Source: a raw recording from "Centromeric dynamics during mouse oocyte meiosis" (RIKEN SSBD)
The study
A collection of confocal time-lapses of mouse oocytes in meiosis, made to follow SUMO, PIAS ligases, Sgo2 and PP2A at centromeres, and centromeric cohesion.

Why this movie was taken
It is one of several similar recordings of oocytes expressing PP2A-B56-mNeonGreen (green), here with H2B-mCherry marking chromosomes (magenta). The B56 isoform, the strain and any treatment are not stated, and there is no separate centromere marker. Single panel; each frame is a maximum projection of 10 confocal planes 2.7 µm apart, so depth is lost and objects at different heights overlap. Scale 0.068 µm per pixel, field 30 µm. 234 frames about 4.3 min apart, 0 to 1002 min; time zero is the start of the file, and the meiotic stage then is not recorded. Eight frames are missing and black. Whole-field jumps are probably the microscope re-centring. Images are smoothed, gamma 0.8, with one fixed contrast per channel for this movie, so a weak channel may show mostly background. Bleaching is uncorrected. The recording was not chosen for what it shows and may be uneventful.

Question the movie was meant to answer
Where is PP2A-B56 relative to the chromosomes during oocyte meiosis, and does its location or level change with time?

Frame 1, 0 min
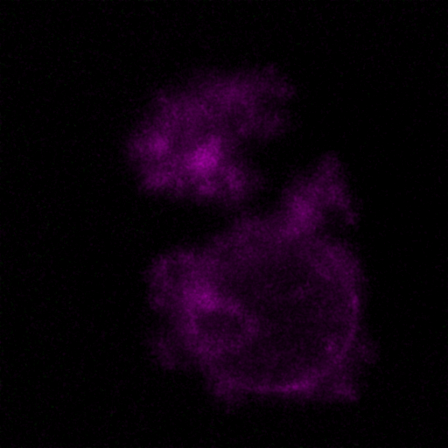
The oocyte is probably still in prophase I arrest, with its chromatin inside an intact germinal vesicle. H2B-mCherry shows diffuse, irregular clouds spread over about 23 µm, a span that fits this large nucleus, rather than compact bivalents. One cloud wraps a dark sphere roughly 10 µm wide in a thin rim, as chromatin does around a nucleolus in prophase oocytes, and a smaller ring may be a second nucleolus. The brighter patches could be clustered pericentromeric heterochromatin, but no centromere marker confirms it. The nuclear envelope is unlabelled, so the stage rests mainly on chromatin form.

If the oocyte resumes meiosis, the envelope should break down and the chromatin condense into 20 bivalents, each a homologous pair held together by crossovers and cohesin. Known work shows that separase cleaves the cohesin subunit Rec8 along the arms at anaphase I, while Sgo2 recruits PP2A-B56 to pericentromeres. There the phosphatase keeps Rec8 dephosphorylated and uncleavable, so sister chromatids stay joined until meiosis II. B56 also helps stabilise kinetochore–microtubule attachments.

The experiment asks when and where PP2A-B56-mNeonGreen joins the chromosomes. It shows no enrichment on the chromatin now. Its sparse signal is thinner over the nucleus than around it, so the fusion is probably kept out by the nuclear envelope as well as being weak.

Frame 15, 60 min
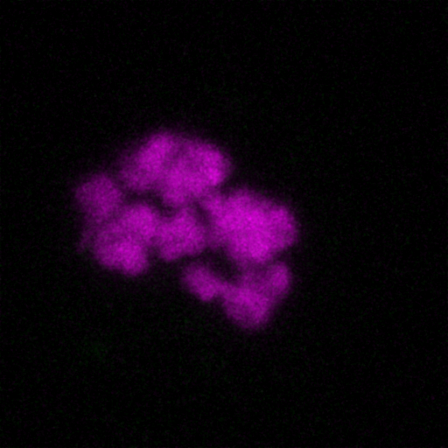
The oocyte has resumed meiosis, and its germinal vesicle has broken down at about 34 min. PP2A-B56-mNeonGreen, sparse over the nucleus until 30 min, abruptly fills a rounded zone about 19–24 µm wide around the chromatin at 34 min, as expected when the envelope becomes permeable. It is briefly brighter there than in the surrounding cytoplasm, perhaps because the old nuclear space is free of organelles. In the same step the thin chromatin shell around the large nucleolus begins to fill in, and by 39 min it has collapsed into a compact mass with only a faint central hollow, as expected when the nucleolus disassembles. Rising Cdk1–cyclin B activity, known to drive envelope breakdown, nucleolar disassembly and condensin action, probably underlies this switch.

The separate chromatin masses gather by 52 min, then resolve into a looser group of stubby lobes about 16 µm across by 60 min. These are probably condensing bivalents, still too overlapped to count. Early microtubules or actin may gather them, but neither is labelled. H2B-mCherry brightens sharply, fitting compaction, although added loading of the reporter could contribute.

The PP2A-B56 flood fades over the next 20–25 min, first leaving a faint haze over all the chromatin. No clear centromere-like foci stand out by 60 min, so access to the chromosomes comes before any visible local recruitment.

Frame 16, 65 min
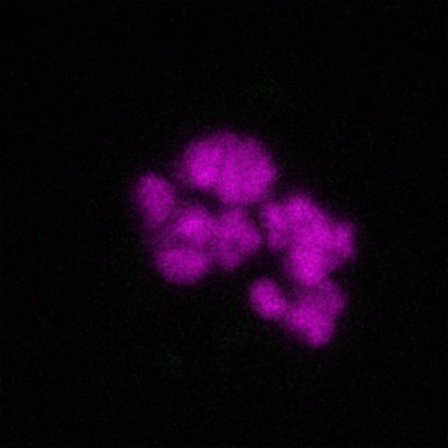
The bivalents are probably still condensing and separating from one another, a modest step in early prometaphase I. The cluster keeps its overall arrangement and roughly 15 µm span, while gaps between neighbours deepen: a cleft opens between the two larger groups, and one small body near the edge becomes a distinct oval about 2.5–3 µm long, a plausible size for a single bivalent. Separation without spreading suggests compaction of each chromosome rather than outward pushing. Condensin is known to shorten and stiffen chromosomes at this stage, and Ki-67 at their surface helps keep them apart in mitotic cells; neither is visible here, and rotation in depth could also expose some gaps.

The group shifts together by about 4 µm, so this displacement could be re-centring or drift and is not evidence of spindle forces. PP2A-B56-mNeonGreen still forms no chromosomal foci, so any centromeric pool remains below detection at this contrast.

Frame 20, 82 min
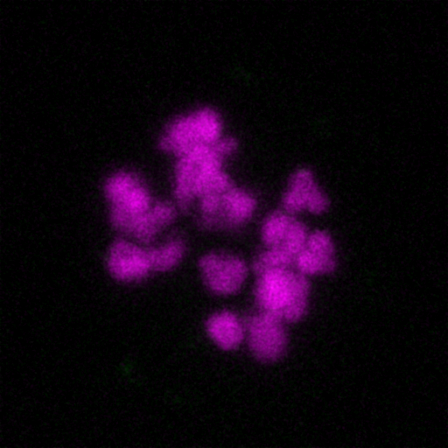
The bivalents are now moving apart as well as individualizing, so early prometaphase I seems to have gained some outward movement. The chromosome group lengthens from about 15 to 17.5 µm. A rounded body about 3 µm wide comes free in the middle by 73 min, and a triangular one then detaches from the large group beside it. The dense mass at one edge stretches into a chain of lobes, and gaps widen around the group's interior. The earlier "separation without spreading" therefore no longer holds.

In mouse oocytes, microtubules growing from many organizing centres form a ball after envelope breakdown, and chromosomes are carried to its surface before forming a belt. The opening interior would fit the start of that process, probably alongside continued condensation, but microtubules are unlabelled and rotation in depth could expose gaps.

PP2A-B56-mNeonGreen still gives no reliable chromosomal foci. What it does show by 82 min is a few small compact patches just outside the chromosome group, the brightest about 10–11 µm from the group's centre. They are well above background, so they are real bodies. They might be microtubule-organizing centres at the rim of the growing spindle, although autofluorescent granules cannot be excluded.

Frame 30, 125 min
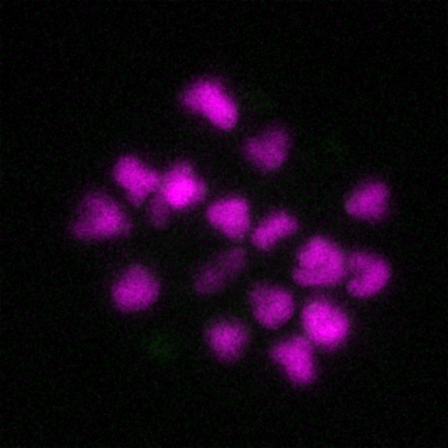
The growing spindle is probably carrying the bivalents outward over its surface, and most have now come apart as individuals. The group widens steadily from about 17.5 to 21–22 µm over 43 min. The chain of lobes splits first, a rod-shaped body leaves its rounded neighbour by 103 min, and two more clusters divide by 125 min. About 16–17 bodies, mostly 2.5–3.5 µm, are now distinguishable; overlap or limited imaging depth could hide the rest of the expected 20. A few are notched or C-shaped, as chiasma-linked homologues can be.

Spreading in all directions, with bodies still across the middle, fits a projected microtubule ball better than a finished belt or metaphase plate. The rod's dimming probably means it is moving in depth.

PP2A-B56-mNeonGreen supports that picture: from 103 to 125 min a faint rounded haze builds up among the bivalents, about 18 µm wide by 125 min, as if the fusion were concentrated in the young spindle. The brightest patch outside the group keeps its place beside it throughout, and two or three smaller ones also sit at the rim, where microtubule-organizing centres would be expected. A few specks now touch bivalents by 125 min, but they are too few and too faint to count as centromeric recruitment.

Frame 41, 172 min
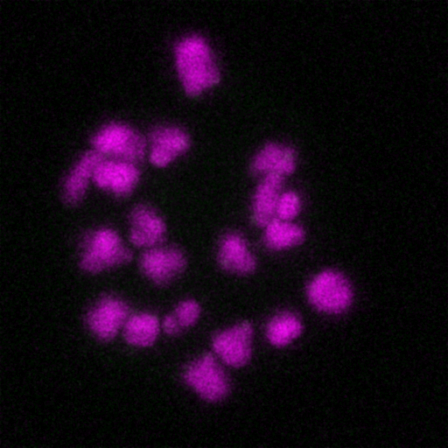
The bivalents are probably being pushed off the middle of the microtubule ball and collected into a prometaphase belt, about 1.5–2 h after envelope breakdown. Those lying across the centre move to the edge between 133 and 155 min, leaving a ring of chromosomes. In other mouse oocytes, chromosomes form a belt around the young spindle before aligning at its equator, and such a belt viewed end-on would look like this. PP2A-B56-mNeonGreen fills the inside of the ring with a rounded haze about 19 µm wide, so a spindle probably occupies the space the chromosomes have left.

The arrangement is not settled: by 172 min three bivalents again overlie the interior, perhaps as the spindle tilts, and one remains well outside the group. The long axis has grown from about 21 to 25 µm while the width changes little. About 19–20 bodies are now distinguishable, close to the expected 20. One small body has become dumbbell-shaped, possibly a bivalent under early pulling, although a turn in depth could also expose two lobes.

PP2A-B56-mNeonGreen also begins to mark the bivalents as small foci: about 9 at 138 min, 17 at 155 min and 19–24 by 163–172 min, nearly all on chromosomes, some as close pairs. Their number and position suggest early centromere or kinetochore recruitment. In fixed wild-type mouse oocytes, centromeric PP2A likewise increases from early to late prometaphase I (PMC12436617). The compact patch outside the group broadens into the haze's edge instead of simply vanishing.

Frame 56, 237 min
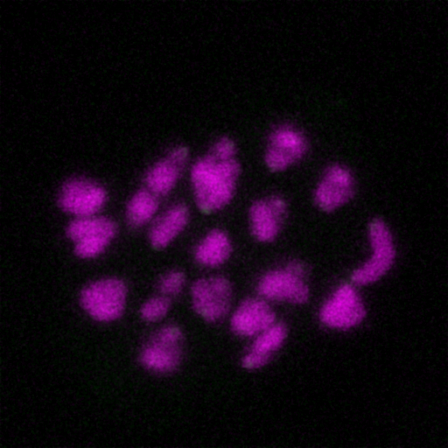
The bivalents are coming under bipolar tension as the microtubule ball probably becomes a two-poled spindle, roughly 3 h after envelope breakdown. The ring persists in loosened form until 194 min. By 215 min it has reorganized and bivalents occupy the interior; the group's longest dimension then eases from about 26 to 23 µm while the perpendicular one narrows to about 17 µm. Several bivalents become slender rods with a shared tilt from 215 min, and one thin body shows two lobes by 237 min.

The faint PP2A-B56-mNeonGreen haze changes shape at the same time: a zone of about 22 by 19 µm at 172 min stretches to about 26 by 17.5 µm by 215–237 min. Its long axis comes to lie within roughly 20–25° of the rods' tilt. Tubulin is unlabelled, but a stretching haze with bivalents turning toward its axis strongly favours bipolarization, with homologous kinetochores pulled toward opposite ends, over random turning. No metaphase plate has formed.

PP2A-B56 foci are now a consistent feature, rising to about 26–33, nearly all on or beside bivalents and often at their tips or edges. Mouse centromeres lie near chromosome ends, so this fits pericentromeric or kinetochore recruitment, though each spot remains faint. The average signal on chromosomes has risen only slightly since 172 min, so the change is mainly sharper local concentration.

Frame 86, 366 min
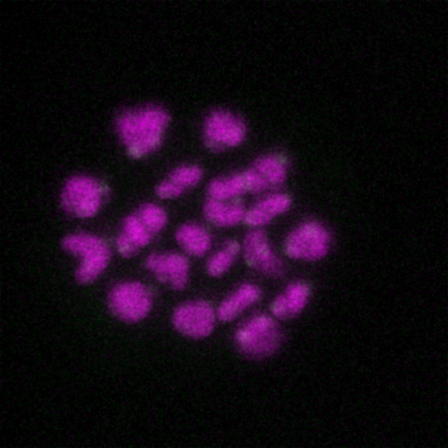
The bivalents are held on a bipolar spindle and draw closer together, while the spindle appears to swing from lying flat in view toward standing on end, about 5.5 h after envelope breakdown. At 254–297 min the faint PP2A-B56-mNeonGreen haze outlines an elongated body about 26 µm long and 17–18 µm wide, with a brighter spot toward each end, probably the spindle and its poles. Slender bivalents lie nearly parallel to its axis, as expected for homologous kinetochores pulled to opposite poles. From 314 min the haze shortens without getting narrower, to about 21 by 18.5 µm at 366 min, which fits a tilt in depth; true shortening could contribute. The chromosome group falls from about 23 to 19–20 µm and becomes rounder. About 20 bodies remain distinguishable, which fits intact bivalents with no homologue separation. Whether a metaphase plate has formed is hard to tell, because a plate seen partly face-on would look like this disc.

PP2A-B56 foci become conspicuous, from about 26 to more than 50, mostly at bivalent tips and edges and often two or more per bivalent. Chromosome signal above its surroundings rises about threefold from 237 to 366 min, whereas H2B-mCherry stays level and the surrounding signal rises much less. This is a real gain at the chromosomes, probably at centromeres, in line with the stepwise build-up of Sgo2 and PP2A through prometaphase I in mouse oocytes (PMC12436617). There PP2A-B56 could protect Rec8 and oppose Aurora B/C at kinetochores. Accumulating reporter may add to it.

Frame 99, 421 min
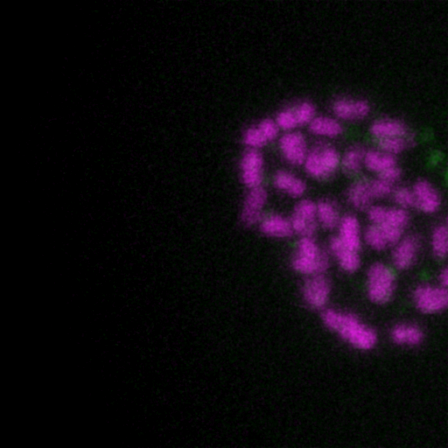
The oocyte has probably entered anaphase I, with separase cutting arm cohesin so that homologues part, about 6.3 h after envelope breakdown. Through 404 min about 20 thick bivalents draw together into a rounded disc, and the faint PP2A-B56-mNeonGreen haze no longer extends as two poles, so the metaphase plate is probably seen nearly along the spindle axis. The group tightens to roughly 15 µm by 413 min, when many bivalents appear split into smaller bodies. By 421 min about 30–35 smaller, mostly rod-like bodies are visible, with others cut off by the field edge. A count heading toward 40 fits 20 bivalents becoming two sets of 20 dyads, and the notched outline at 417–421 min suggests two offset, overlapping sets. Cohesion failure is a less likely alternative. The 9 µm shift could be re-centring.

PP2A-B56 on the chromosomes peaks just before this split: its excess over the surroundings rises by about half from 366 to 404 min, with bright foci at bivalent tips, edges and inner faces, where it could shield pericentromeric Rec8. From 413 to 421 min the excess falls by about a third and the foci lose contrast, so the pool starts to leave, or spread, as homologues part. New, brighter patches at 421 min lie mostly between chromosomes instead. They may be bundles of the forming central spindle; in sister recordings, similar patches fill the gap between the two separated chromosome sets.

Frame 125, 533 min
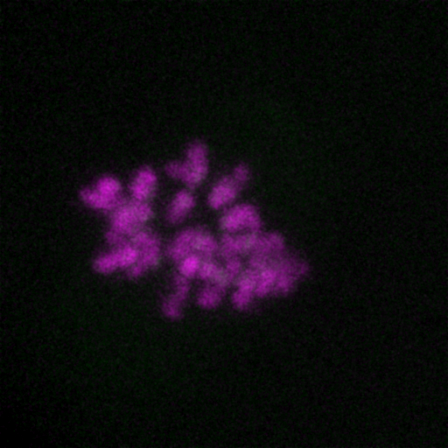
The oocyte has completed anaphase I and entered meiosis II, and PP2A-B56-mNeonGreen transfers from chromosome foci to the zone between the separating sets. Separate patches around and between the chromosomes at 426–430 min collect on one side of the followed set at 434 min, merge into a smooth crescent by 439 min, and sharpen into a far brighter arc by 447 min. By 456–460 min this is a tailed ring about 5–6 µm across, and by 490–503 min a flattened bar about 7 µm long. That sequence fits central-spindle bundles squeezed into a midbody by cytokinesis. A second chromosome set, seen beyond it from 469 to 507 min, supports this. PP2A-B56 is reported to work with KIF4A in regulating the anaphase central spindle (PMC7108865). The midbody is still bright at 512 min and leaves as the view moves off it, so its loss by 516 min is not dispersal.

Foci on the followed chromosomes fade to near background from 430 to about 475 min, leaving a diffuse signal over the chromatin, and reappear from about 480 min. This parallels endogenous Sgo2, which is displaced at meiosis I exit and recruited again in meiosis II (PMC12436617).

The followed set is probably the one kept by the oocyte. It packs into a curved mass at 447–460 min, loosens at 477 min, spreads over about 25–30 µm at 512–516 min, then gathers within roughly 15 µm by 533 min. A faint PP2A-B56 haze about 30 µm long surrounds the dyads at 516–520 min and shortens with them, probably the assembling meiosis II spindle.

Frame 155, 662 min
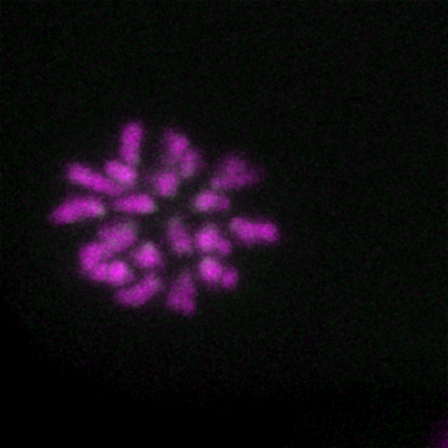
The oocyte is assembling a metaphase II plate, and its spindle seems to swing until we look down its axis. At 533–555 min a faint PP2A-B56-mNeonGreen haze extends from both sides of the dyads, about 22–23 µm long and 15 µm wide, and the crowded dyads line up as rods along it, so the probable spindle lies in view. By 598 min the haze has shrunk to about 17 by 15 µm, little more than a halo, while the dyads form a rosette pointing outward from a hollow centre. That is how a spindle seen from its pole would appear, with centromeres held inward and arms splayed outward. The layout persists while the hollow fills in somewhat by 662 min. About 20 bodies are distinguishable, supporting one retained set of intact dyads rather than prematurely separated chromatids. The lasting rosette fits the approach to metaphase II arrest, where Emi2 is known to restrain APC/C.

PP2A-B56 strengthens on these dyads: its excess over the surroundings roughly doubles from 533 to 662 min, while H2B-mCherry rises only about 10%. It recurs at the inward-facing ends, and relative to H2B-mCherry it is about twice as strong near the centre as at the outer arm tips. This makes pericentromeric enrichment convincing, although no centromere marker confirms it and a weaker signal covers the arms. It could support kinetochore attachment; protection cannot be assumed, because PP2A and Sgo2 at metaphase II centromeres do not robustly shield cohesin from active separase (PMC12436617). Chromatin entering the far field edge at 662 min could belong to the first polar body.

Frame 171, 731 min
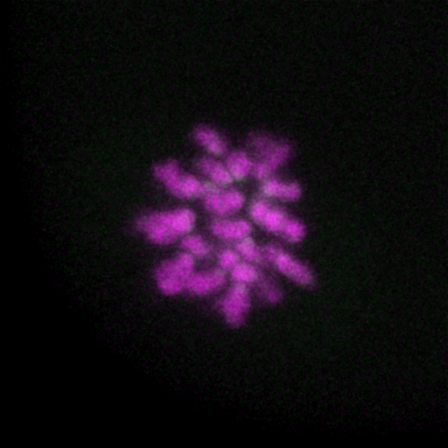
The oocyte is holding its dyads in a metaphase II configuration, with no sign of anaphase II. About 20 bodies remain distinguishable, and none resolve into separated sister chromatids. Peripheral dyads keep their outward-pointing arms, while inner ones move into the hollow, which shrinks in steps from 697 min and leaves only small gaps by 731 min. The group narrows from about 16 to 12 µm along one axis but stays near 13–14 µm along the other. One-sided shortening fits a tilting spindle better than tighter packing, because faint PP2A-B56-mNeonGreen haze now emerges on opposite sides of the plate by 731 min, as spindle halves would when their axis starts to leave the line of view.

PP2A-B56 persists at the inward ends of several dyads and keeps increasing: its excess over the surroundings grows by about a quarter from 662 to 731 min, with little change in H2B-mCherry. The chromosomes therefore hold a growing pool during the arrest, through continued recruitment, accumulating reporter, or both. It is strongest toward the centromeric ends but also covers the arms. The cytoplasmic haze ends along a curved boundary several µm from the dyads, probably the oocyte cortex, near which metaphase II spindles are known to be held.

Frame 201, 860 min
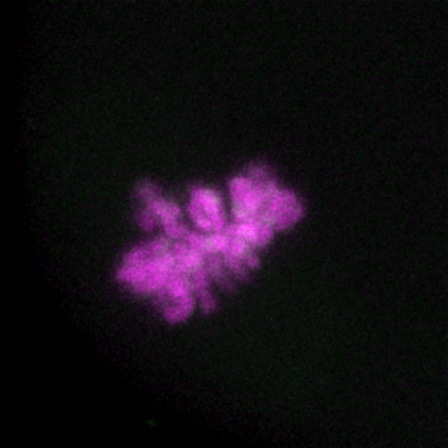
The metaphase II spindle is rolling, so its chromosome plate is turning from nearly face-on toward edge-on. The change is uneven: the hollow disappears by 796 min while the outward-pointing rods lose their radial order, yet many dyads remain separable through 839 min. By 860 min they overlap in an oblong band about 13 µm long and 9 µm wide, with arms projecting from both sides. Over the same period, faint PP2A-B56-mNeonGreen lobes flanking the plate lengthen on opposite sides, across the plate's long axis. Tubulin is unlabelled, but two lengthening lobes are what spindle halves should look like as they come into view, so tilt explains the narrowing better than compaction. Metaphase II spindles are known to be held near and parallel to the cortex by an actin-dependent system (PMC8448345), and either the spindle or the whole egg could be turning.

Overlap prevents a reliable count at 860 min, but no two sets separate, so nothing indicates anaphase II; arrest probably continues.

PP2A-B56 on the plate continues to strengthen, by roughly 40% above its surroundings from 731 to 860 min, while the cytoplasm changes little. H2B-mCherry also brightens by about 15%, partly because chromosomes overlap more, so some of the gain is geometric. Its brightest spots lie mostly in the plate's interior, compatible with a retained pericentromeric pool, but crowding makes it hard to assign to individual chromosome ends.

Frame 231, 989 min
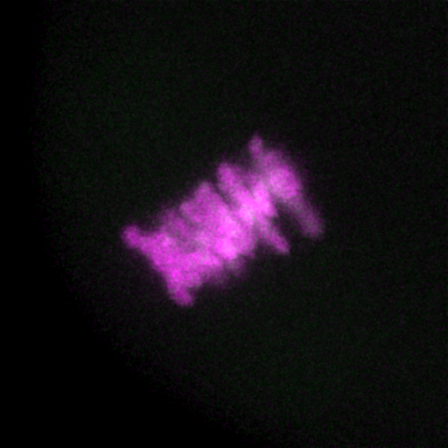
The metaphase II plate has probably finished turning edge-on, so the oocyte is seen holding aligned dyads rather than starting anaphase II. Alignment is uneven. Rods protrude from both flanks from 882 min, one body lies apart from the plate at 925 min but is no longer separate by 946 min, and a straight band with parallel crossing rods appears by 968–989 min. It is now about 12 µm long and 7 µm across. Faint PP2A-B56-mNeonGreen lobes stand on both flanks, as the two halves of a spindle seen from the side would.

Rods spanning the band fit sister chromatids joined at centromeres near the midline, their arms opening to opposite sides after arm cohesin was lost in meiosis I. The plate stands roughly perpendicular to the probable cortex, and the two lobes lie along it, so the spindle is probably parallel to the surface, as known for arrested mouse eggs (PMC8448345).

PP2A-B56 shows no loss during this arrest. Its excess on the plate rises by a further quarter from 860 to 989 min, though H2B-mCherry brightens too as the chromosomes stack up. Relative to H2B-mCherry it is strongest along the band's midline and falls off toward the arm tips, which places the main pool where joined centromeres should lie. Individual chromosomes can no longer be assigned.

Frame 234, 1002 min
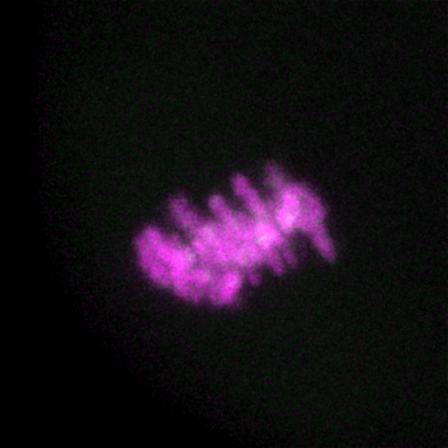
The oocyte ends the recording still holding its dyads in a metaphase II plate, about 16 h after envelope breakdown. No gap opens along the band's midline and no two sets move apart, so there is no sign of anaphase II. The plate is not rigid, however. Over 13 min its axis swings by roughly 10–15° while its length stays near 12 µm, and rods on both flanks change prominence from frame to frame. By 1002 min several parallel arms stand out along one side while one end has become a bulkier mass. The spindle is probably still rocking near the cortex, with individual dyads shifting on their microtubules, although turning in depth would also expose and hide arms.

PP2A-B56-mNeonGreen still peaks inside the band, where centromeres should lie, without a clear change over these last minutes. Across the movie it entered the nuclear space at envelope breakdown, formed foci on bivalents from early prometaphase I, and strengthened there until metaphase I. It then shifted to the central spindle and midbody during the first division, where it was brightest of all, and returned to the dyads to build up steadily through metaphase II.

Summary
The oocyte passed from probable prophase arrest to a metaphase II plate, following known logic: separase removes arm cohesin at anaphase I, while Sgo2-recruited PP2A-B56 protects pericentromeric Rec8 so sister chromatids stay paired. Germinal vesicle breakdown came at about 34 min, when PP2A-B56, until then excluded, flooded the nuclear space; the chromatin shell around the nucleolus had collapsed by 39 min. Condensing bivalents individualized and spread by 125 min, as if carried outward on a microtubule ball, and formed a transient ring around 155 min. By 215–297 min a faint PP2A-B56 haze had stretched into a two-ended, spindle-like body with slender bivalents nearly parallel to it. It then apparently tilted, so about 20 bivalents gathered as a disc until 404 min. Smaller bodies at 413–421 min mark probable anaphase I, and a bright PP2A-B56 arc and ring from 447 min mark the closing midzone. The retained dyads spread at 512 min, gathered, and formed a rosette by 598 min. The plate then turned, with its probable spindle, from nearly face-on to edge-on by 968–989 min. No sister sets separated by 1002 min, fitting metaphase II arrest. Tubulin, envelope and cohesin were unlabelled, so these mechanisms are inferred.

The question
The movie answers well for location, and partly for level. PP2A-B56-mNeonGreen was kept out of the nucleus until envelope breakdown. Foci on bivalents became convincing at about 138–155 min, roughly 2 h after breakdown, and grew from about 17 to more than 50 by 366 min, mainly at tips and edges. Chromosome signal above the surroundings rose about sixfold from 172 to 404 min. As homologues parted, the foci faded to near background while PP2A-B56 collected between the sets, becoming a crescent at 439 min, a ring by 456–460 min and a bar that left the view at about 512 min. Foci returned from about 480 min, and the chromosome excess then rose about fourfold from 533 to 989 min, strongest at inward dyad ends and later along the plate's midline. In prometaphase the fusion also faintly marked the spindle region. These rises exceed those of H2B-mCherry and cytoplasm, but chromosome overlap, accumulating reporter and uncorrected bleaching prevent absolute measurement, and no centromere marker confirms the site.

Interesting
1. PP2A-B56 left the chromosome foci and concentrated at the anaphase I midzone and midbody within about 30 min, then reappeared on the dyads. Three sister recordings show the same bright midzone or midbody. The return parallels the reported displacement and re-recruitment of Sgo2 (PMC12436617), and the midzone pool could act with KIF4A, a known partner at the central spindle (PMC7108865). I am confident of the relocation, less of the partners. Sgo2 and PRC1 co-labelling, an mNeonGreen-only control and a B56 mutant unable to bind LxxIxE motifs would test it.

2. Chromosomal PP2A-B56 built up through prometaphase I, starting before the haze became clearly two-ended at 215 min. Tension is therefore unlikely to be needed for first recruitment, though it may promote the later rise. Fixed mouse oocytes show a similar increase (PMC12436617). Accumulating reporter could contribute. Confidence in the rise is high, in its cause low. Endogenous tagging, centromere-to-cytoplasm ratios and nocodazole or Sgo2 depletion would separate these.

3. PP2A-B56 kept rising on dyads during metaphase II, although work in mouse oocytes finds that PP2A and Sgo2 there do not robustly protect cohesin (PMC12436617). The late pool may serve kinetochores more than protection. Confidence is low; testing would need Sgo2- and BubR1-binding mutants of B56 with cohesin assays in metaphase II.

4. The metaphase II plate turned over about 4–5 h and was still swinging at the end, without sister separation, while spindle-like lobes came into view beside it. The spindle may rotate near the cortex through actin-driven forces, or the whole egg may have rolled. Reorientation is now fairly certain; its cause is not. Labelling tubulin and the cortex, tracking in 3D and inhibiting Arp2/3 would distinguish them.

